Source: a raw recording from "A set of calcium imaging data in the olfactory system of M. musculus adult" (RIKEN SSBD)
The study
The authors use two-photon GCaMP imaging in living adult mice to record sensory neurons in the nasal epithelium, their axon terminals in olfactory bulb glomeruli, and mitral/tufted (M/T) cells, comparing activity during nasal airflow and during odors at several dilutions.

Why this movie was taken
It is one of a series of short scans of the dorsal bulb in an anesthetized mouse, recording M/T cell dendrites in glomeruli with GCaMP3 (brighter when calcium rises). No odor is listed; sniff times and breathing type are unknown. Both panels show the same 509 x 56 µm strip, about 0.66 µm per displayed pixel. Top: fluorescence in gray, fixed contrast, lightly smoothed. Bottom: dF/F against the whole-movie mean, blurred by 5 µm; black no change, red +12%, yellow +32%, white +60% or more, blue -10%, cyan -20%. Because the reference is the movie mean, not a resting baseline, colors show only relative change, and dim areas may be noisy. There are 120 frames, 0.061 s apart, 0.0 to 7.3 s. Motion and bleaching are not corrected. The recording was not chosen for its content and may be uneventful. No label identifies individual cells or glomeruli.

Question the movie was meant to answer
With no odor listed, does calcium fluorescence in the M/T dendrites change over the recording, and if so where and with what timing?

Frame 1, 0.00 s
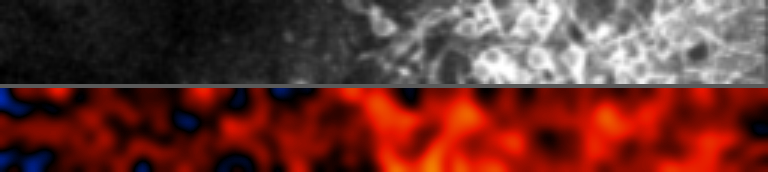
Mitral and tufted (M/T) cells are the bulb's output neurons. Each normally sends an apical dendrite into one glomerulus, where its tuft receives glutamate from sensory axons that share one odorant receptor, while periglomerular and short-axon cells shape that input by inhibition. Spikes and synaptic drive let calcium into the dendrites, and GCaMP3 brightens with a lag, fading over some hundreds of milliseconds. Even without odor, airflow can excite sensory neurons, some of which are mechanosensitive in other work, so M/T calcium may follow breathing. This scan asks whether such changes occur when no odor is listed.

GCaMP3-bearing tissue fills roughly half the strip, with a mesh of neurites and ring-like profiles about 10-15 µm wide. These are probably cell bodies whose nuclei exclude the sensor, perhaps superficial tufted or juxtaglomerular cells. The other half is dim, either weakly expressing or out of the focal plane.

The labelled tissue starts broadly above its own movie mean, by about 10-20%, most strongly near the border with the dim tissue. Calcium may therefore be relatively high now, as during shared spontaneous or breathing-related drive, but later bleaching or a focus shift could give the same offset. The dim side's patchy deviations are probably noise.

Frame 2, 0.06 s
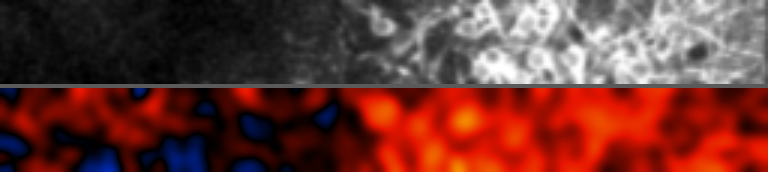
The labelled M/T tissue holds its raised signal and looks slightly more evenly elevated than one frame ago, at roughly 12-20% above its movie mean. The strongest part is still among the ring-like profiles and neurites near the dim border. One 61 ms step is short compared with GCaMP3's decay, so calcium raised by earlier spiking or synaptic input should persist like this, and the small gain in evenness is within frame-to-frame flicker. No onset or spread from one glomerular tuft to another can be read from it.

The dim side behaves differently: its patches above and below the mean rearrange almost completely in one frame. GCaMP3 could not lose a real calcium rise that quickly, which strengthens the earlier reading that these patches are noise.

The ring-like profiles keep their positions, so there is no obvious sideways tissue movement. Shared excitation remains possible, but a slow decline from bleaching or a focus change would look the same until the signal falls or rises again.

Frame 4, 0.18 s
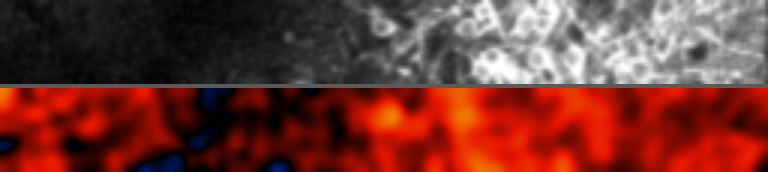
The labelled cells hold their raised calcium signal for another 0.12 s with no clear onset or decay, as expected if GCaMP3 is still reporting earlier activity, or if the offset comes from slow bleaching or a focus change. Most of the tissue stays about 10-20% above its movie mean. The solitary ring-like cell at the dim border and the cluster of cell bodies beside it remain among the highest, around 15-20%. This elevation recurs from frame to frame, unlike much of the dim-side flicker, so it probably belongs to those cells or the neurites around them. Whether they are more active or just more sensitive to a small focus change cannot be told yet.

The far end of the dim side may also be responding. Averaged over its whole area, its signal climbs step by step from about 3% to 7% above the mean since the start, while the dim tissue next to the border stays near 2%. Single patches there are too dim to trust, but a rise shared by one part and not its neighbour would suit weakly labelled glomerular neuropil. One brief rise in such a dim area does not establish it.

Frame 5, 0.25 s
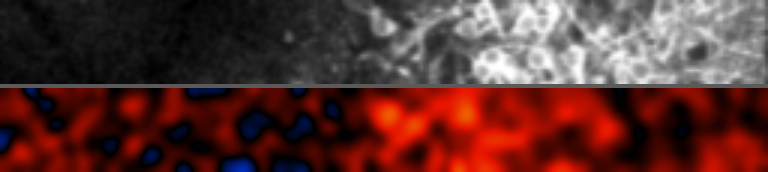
The labelled M/T tissue no longer behaves as one unit: its fluorescence falls most in the mesh of neurites far from the dim border, while the cell bodies near that border stay raised. In the mesh, much of the signal drops from roughly 8-12% above the movie mean to about 0-6%, whereas the solitary ring-like cell and its neighbouring cluster remain near 10-20%. Calcium may be clearing from the neurites after a shared burst of drive, with somata lagging because their larger volume per membrane area slows clearance.

Losing about half of the excess in 61 ms is fast for GCaMP3, so a small focus shift could contribute. An overall change in light fits poorly: the far dim end loses its positive lean in the same frame, but the dim tissue between it and the border hardly changes. The fall therefore belongs to some territories and not to others. Smooth bleaching alone would be too slow and does not explain this step. Whether the mesh stays low or rebounds will help separate calcium decay from flicker.

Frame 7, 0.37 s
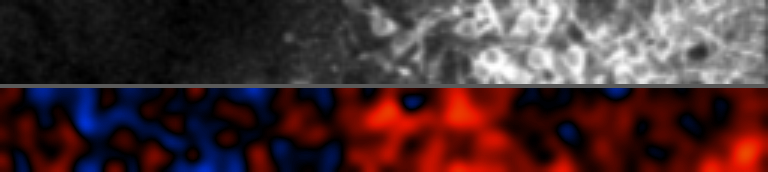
The labelled tissue keeps losing its excess signal, and the loss now includes the cell bodies and neurites in the middle of the labelled half. There, fluorescence falls from roughly 10-15% above the movie mean to about 0-6% over two frames. The mesh beyond does not rebound, which makes single-frame flicker less likely. A decline over some 0.2 s fits GCaMP3 reporting calcium being pumped out after a shared burst; its fluorescence decays at about 1-5 per second in other work [PMC4630588]. The far dim end falls to its mean in parallel, so it may share this time course, and focus movement is not excluded.

The solitary ring-like cell and the nearest part of its neighbouring cluster stay about 10-18% up, only slightly lower than before. A uniform dimming would not spare them, so either their calcium clears later or they respond differently to a focus shift. Since some somata in the middle fall too, my idea that somata as a class lag neurites looks weaker. One patch at the far end of the mesh holds near 15% for two frames, too briefly to call a separate glomerular response.

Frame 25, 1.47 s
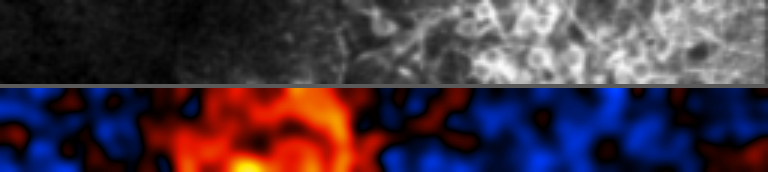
A glomerulus-sized territory beside the border, on its dim side, has been excited, probably because sensory axons delivered glutamate to its M/T tufts. GCaMP3 there began to rise near 0.95 s, jumped at 1.23 s to roughly 20-25% in its brighter half, and has stayed high, locally above 30%, to 1.47 s. The active patch is about 115-120 µm wide with steady edges, as expected when one glomerulus's tufts share input. A thin curved neurite along its rim brightens with it without moving, so it is probably an active dendrite of this glomerulus.

The labelled tissue meanwhile runs a rhythm of its own, with peaks near 0.49, 0.86 and 1.23 s and troughs near 0.74, 1.04 and 1.47 s, each swing about 5-9%. A second dim patch, farther from the border, swings almost in step, while the excited territory between them does not. One cycle per 0.37 s, about 2.7 Hz, suits breathing in an anesthetized mouse, normally 2-4 Hz [PMC7378796]. Airflow-driven input to some glomeruli and not others is therefore plausible, and light change is not. Beneath the rhythm, the labelled cells lose their starting excess over about a second, through calcium clearance or early bleaching.

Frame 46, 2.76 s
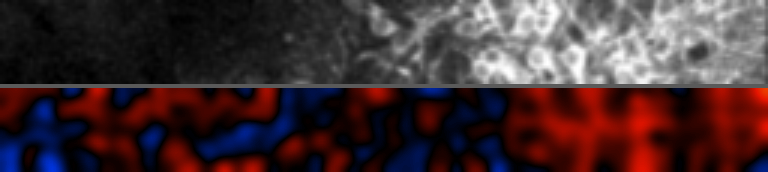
The excited glomerular territory has gone quiet: its M/T tufts lost most of their calcium excess between 1.47 and 1.66 s and were back at the movie mean by about 1.8 s. They then dipped about 5-12% below it at 2.2-2.4 s. A fall over roughly 0.3 s is what GCaMP3 would show when a burst ends and calcium is pumped out. The whole episode lasted about 0.8 s, or two cycles of the faster rhythm, so the territory is not simply driven once per breath. Its slight lift at 2.64-2.76 s, around 2-3% on average, is barely above flicker.

The labelled cells and mesh keep cycling, with peaks near 1.6, 2.0, 2.3 and 2.7 s and troughs near 1.84, 2.21 and 2.58 s. The second dim patch, beyond the territory, peaks with them at 1.66, 2.03, 2.39 and 2.76 s. The rise to 5-12% at 2.70-2.76 s is one of these cycles, not a separate rebound. Because the quiet territory lies between two cycling regions, the rhythm is probably breathing-paced calcium in particular glomeruli, although tissue movement could add to it.

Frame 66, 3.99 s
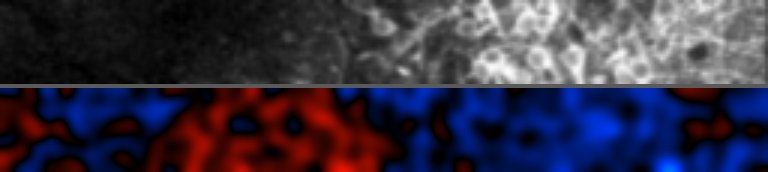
The glomerulus-sized territory on the dim side of the border is probably being excited again, weakly. Its GCaMP3 lay about 3-8% below the movie mean from 3.25 to 3.75 s, crossed it near 3.87 s and reached about 8-15% above in places by 3.99 s, or some 4% averaged over the whole patch. The rise fills the same outline as the first burst and again includes the thin curved neurite on the rim, which argues against chance noise. It fits a smaller dose of shared glutamate input to the same M/T tufts. The rim neurite brightens in place, so its clearer look is better explained by dendritic calcium than by movement into focus.

The labelled tissue and the second dim patch keep their 0.37 s rhythm, with labelled peaks near 3.13, 3.50 and 3.87 s. Its baseline has sunk so that troughs now reach 5-8% below the mean, as at 3.68 s. The mesh is entering another trough at 3.99 s, so its low signal beside the active territory follows its own cycle and needs no inhibition from this glomerulus. The slow downward drift could be bleaching.

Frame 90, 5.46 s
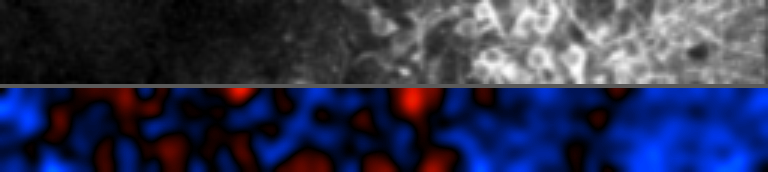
The glomerulus-sized territory was excited twice more in quick succession and then fell quiet. The rise under way at 3.99 s went no higher and was over by about 4.15 s. A second one of similar size, around 3-4% on average and about 8-12% in places, came at 4.61-4.79 s within the same edges. By 5.16-5.34 s the M/T tufts lay about 5-12% below the movie mean. These small events last 0.2-0.3 s and come 0.7 s apart, so glutamate input to this glomerulus arrives irregularly and in unequal doses.

The labelled tissue keeps its breathing-like rhythm, reaching 3-4% above the mean near 4.54 s and up to 2% near 4.97 s and falling to about 5-8% below at the troughs of 4.05, 4.42 and 5.16 s. It does not lie low throughout, and its troughs come whether the territory is active or silent, which argues against inhibition from this glomerulus. Both regions dip together at 5.15-5.22 s, so some shared change in focus or light remains possible.

Neurites at the border stay locally raised from 5.28 to 5.46 s, by roughly 10-20%. Their neighbours keep the same arrangement and brightness, so calcium confined to a few dendrites is somewhat more likely than a focus shift.

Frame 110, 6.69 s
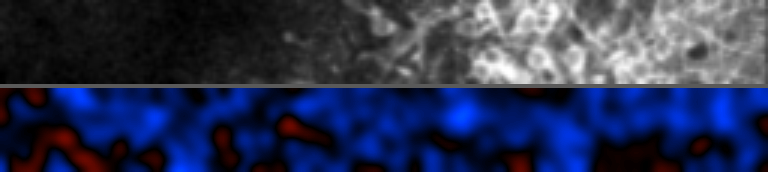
The glomerulus-sized territory beside the border stays quiet throughout, with no burst: from 5.5 to 6.69 s its neuropil remains about 2-5% below the movie mean on average. The tufts therefore receive no strong shared drive for more than a second, although about three cycles of the breathing-like rhythm pass. Input on every breath is ruled out for this glomerulus unless it is too weak to see.

The labelled mesh and cell bodies keep cycling, with troughs near 5.53, 5.86, 6.26 and 6.63 s and peaks near 5.68, 6.1 and 6.42 s. The mesh is lowest, about 7-8% below its mean, at 5.53 and 5.83 s, and recovers by 6.02 s, so bleaching alone cannot explain the low stretch. The second dim patch rises with these cells at 6.08 and 6.45 s. Swings confined to certain patches favour breathing-paced glomerular activity over one movement of the whole field.

One small process inside the quiet territory brightens abruptly at 6.26 s and stays raised by roughly 10-20% to 6.69 s. A similar bead nearby does not change, so calcium in a single dendrite or small cell is more likely than a focus shift, though that is not excluded.

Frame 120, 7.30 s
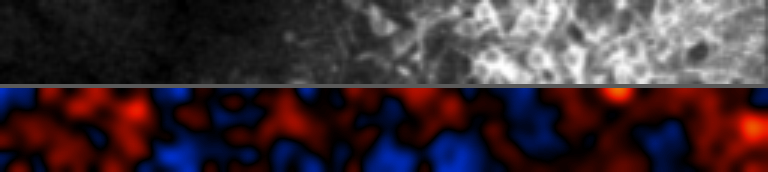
M/T tufts in the glomerulus-sized territory beside the border were excited strongly again, probably by another burst of shared glutamate input. Their GCaMP3 signal left its low level at about 6.75 s, reached about 15-20% above the movie mean in places by 6.94 s, held until 7.05 s, then fell close to the mean by 7.24 s. The patch keeps the same sharp curved edge toward the labelled tissue, supporting one glomerulus, and the rim neurite lights up with it. A fall with a half-time near 0.2 s lies within GCaMP3's known decay range [PMC4630588], so no focus movement is needed to explain it. The small process raised since 6.26 s stays bright.

The extreme far corner of the dim side also rises from 6.75 s and stays up until about 7.18 s, while the cycling patch between it and the territory does not join. Two separate glomeruli may have been driven at nearly the same time, as an occasional deeper breath could do.

The mesh and cell bodies peak near 6.82 s, dip near 7.03 s and rise again from 7.18 s. This is their usual 0.37 s rhythm, so neither inhibition during the burst nor release after it is needed.

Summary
In the olfactory bulb, each M/T cell normally sends its apical tuft into one glomerulus, where sensory axons of one receptor type excite it and local interneurons restrain it. Spikes and synaptic drive raise dendritic calcium, which GCaMP3 reports with a lag.

Here, a dim territory about 115-120 µm wide, probably one glomerulus, showed two strong bursts. The first ran from about 0.95 to 1.8 s, locally 20-30% at its height; the last ran from about 6.75 to 7.2 s, at 15-20%. Two weaker, shorter rises came at 3.9-4.1 and 4.6-4.8 s within the same edges.

The brighter mesh and cell bodies lost a starting excess of about 10% over roughly a second. Throughout, they also swung by about 5-8% every 0.37 s, close to 2.7 Hz. A second dim patch, on the far side of the bursting territory, followed almost in step. The territory between them did not. My early descriptions of falls, rebounds and lows in the mesh were single cycles of this rhythm on a slowly drifting baseline.

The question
Yes, fluorescence changes with no odor listed, in two ways. One glomerulus-sized territory bursts irregularly, with peaks near 1.35, 4.0, 4.7 and 6.95 s. The labelled tissue and a separate dim patch cycle at about 2.7 Hz for the whole recording. That pace lies within anesthetized breathing, 2-4 Hz [PMC7378796], and airflow can drive sensory neurons without odor, so breath-paced input is the likeliest source. Three sister scans show a rhythm near 2.7-2.8 Hz in sharply bounded patches too, which makes overall light change an unlikely cause. Tissue movement may still add to it. Without a breathing trace the link to breaths is inferred, and the movie cannot show that either region contains only M/T dendrites.

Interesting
1. Neighbouring glomeruli seem to follow airflow differently: two regions cycle, while the one between them stays out of the rhythm and bursts on its own schedule. Different mechanosensitivity of their receptors could do this. I am moderately confident. Recording breathing, then blocking the nostril or driving artificial sniffs, would test it.

2. The strong bursts outlast a breathing cycle and recur irregularly. In another study of anesthetized mice, the only spontaneous glomerular calcium transients came with infrequent deep breaths [PMC3578271], so deeper breaths are a candidate. The extreme far corner of the dim side also rose with the last burst. Spontaneous bursting of external tufted cells is another. My confidence is low. A breathing trace and glutamate receptor block would separate them.

3. Small processes brightened while the territory was quiet: border neurites at 5.28-5.46 s, and one process inside the territory from 6.26 s to the end. Neighbouring structures kept their place and brightness, so calcium in single dendrites or small cells is somewhat more likely than focus movement. Fast volume imaging of sparsely labelled cells, with a calcium-insensitive red protein, could decide.

